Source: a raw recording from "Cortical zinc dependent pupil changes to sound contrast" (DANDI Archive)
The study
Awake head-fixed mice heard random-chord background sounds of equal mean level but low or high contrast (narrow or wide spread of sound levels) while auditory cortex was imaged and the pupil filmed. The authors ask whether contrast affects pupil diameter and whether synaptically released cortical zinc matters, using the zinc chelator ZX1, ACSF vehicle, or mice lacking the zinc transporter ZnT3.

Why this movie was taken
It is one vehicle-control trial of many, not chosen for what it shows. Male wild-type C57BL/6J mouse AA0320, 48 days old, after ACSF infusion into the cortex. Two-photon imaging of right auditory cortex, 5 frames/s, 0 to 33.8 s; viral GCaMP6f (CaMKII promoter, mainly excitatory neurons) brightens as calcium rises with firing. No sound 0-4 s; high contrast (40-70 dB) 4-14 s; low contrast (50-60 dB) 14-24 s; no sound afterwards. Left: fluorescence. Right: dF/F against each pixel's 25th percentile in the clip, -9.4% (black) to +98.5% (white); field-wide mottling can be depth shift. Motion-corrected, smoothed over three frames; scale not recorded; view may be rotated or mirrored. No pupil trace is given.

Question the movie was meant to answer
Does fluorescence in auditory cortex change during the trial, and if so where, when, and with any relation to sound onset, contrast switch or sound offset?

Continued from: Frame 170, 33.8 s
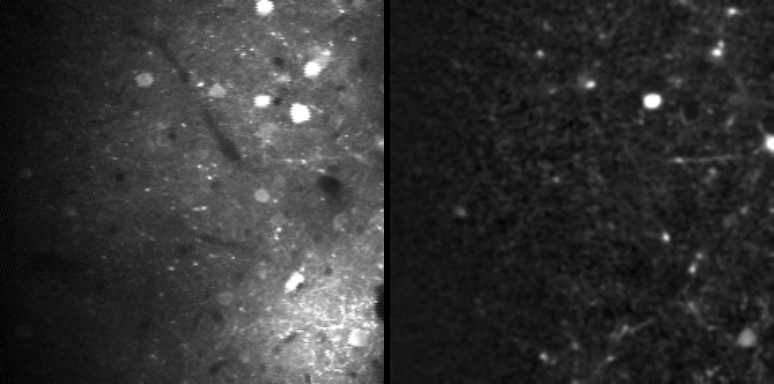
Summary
Excitatory neurons of auditory cortex fire when thalamic and local inputs drive them. Spikes admit calcium, GCaMP6f brightens, and the signal fades as calcium is cleared. In this trial small groups of cells and neurites took turns, over slow neuropil swings of a few percent.

In silence (0-4 s), one neuron and a tissue-edge source were already raised and then declined. During high contrast (4-14 s), an upper edge source turned on from 8.0 s and a neighbouring cell peaked near 12.2 s. During low contrast (14-24 s), the first of these rebrightened at 14.4-15.0 s, paired neurites peaked near 19.8 s and one neuron fired at 22.4-22.8 s. Around offset, a pyramid-shaped cell lit up from 24.2 s, and a bright-group neuron and an edge cell followed at 25.0-25.6 s. The tightest cluster came at 29.0-30.2 s, when about six cells in separate places became active, including that same bright-group neuron firing again. The edge cell probably also fired again, near 31 and 33.8 s.

Tissue movement was strongest at 4.0-5.4 s, taking off within one frame of sound onset. It returned more weakly later and probably produced many of the neurite changes.

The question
Partly. Fluorescence clearly changes in individual somata and neurites scattered across the field, but no population response could be tied to sound. At onset, neuropil fell by about 3% during the tissue shift, which could hide a small rise and may itself be a sound-evoked twitch. At the switch, neuropil changed by less than 1%; one edge source rose within a second, together with mottling. At offset, neuropil rose by under 1%, and one pyramidal cell began about 0.2-0.4 s later, a candidate response that needs repetition. By the same neuropil measure, four of five other trials, from other mice, rose 2-6% at onset, and several rose at offset, so a sizeable response would have been detectable where movement did not mask it. One trial cannot exclude weak or sparse responses, and says nothing about zinc or pupil.

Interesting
1. Separated neurons fired nearly together in late silence (29.0-30.2 s), as neuropil across the field brightened by about 4% with little tissue shift. This could be shared drive from arousal. Confidence is moderate, because neuropil swings of similar size occurred at other times and overlap may be chance. Test it by aligning such clusters to pupil and locomotion across trials, against time-shuffled activity.

2. Calcium outlasted a brief burst in some somata. One neuron took over two seconds to halve after firing at 25.4 s, then fired again at 30.0 s and stayed clipped at the top of the range to 33.8 s, although its rim rose again near 31.8 s and then declined. Attached processes of other cells emptied first (12.8, 23.6, 30.0 s). I am fairly sure of the pattern but less sure of the cause: repeated firing, a large calcium load, slower somatic clearance or drift. Simultaneous cell-attached recording with volumetric imaging would separate these.

3. Several somata look filled rather than ring-shaped and stayed within about 12% of baseline throughout. They may overexpress the sensor, with it entering the nucleus and blunting responses. Saturation could mimic this in the brightest ones but not in the paler ones, which are well below the display ceiling. They may also simply have been silent. Confidence is moderate. Test with a nuclear marker and evoked spikes.

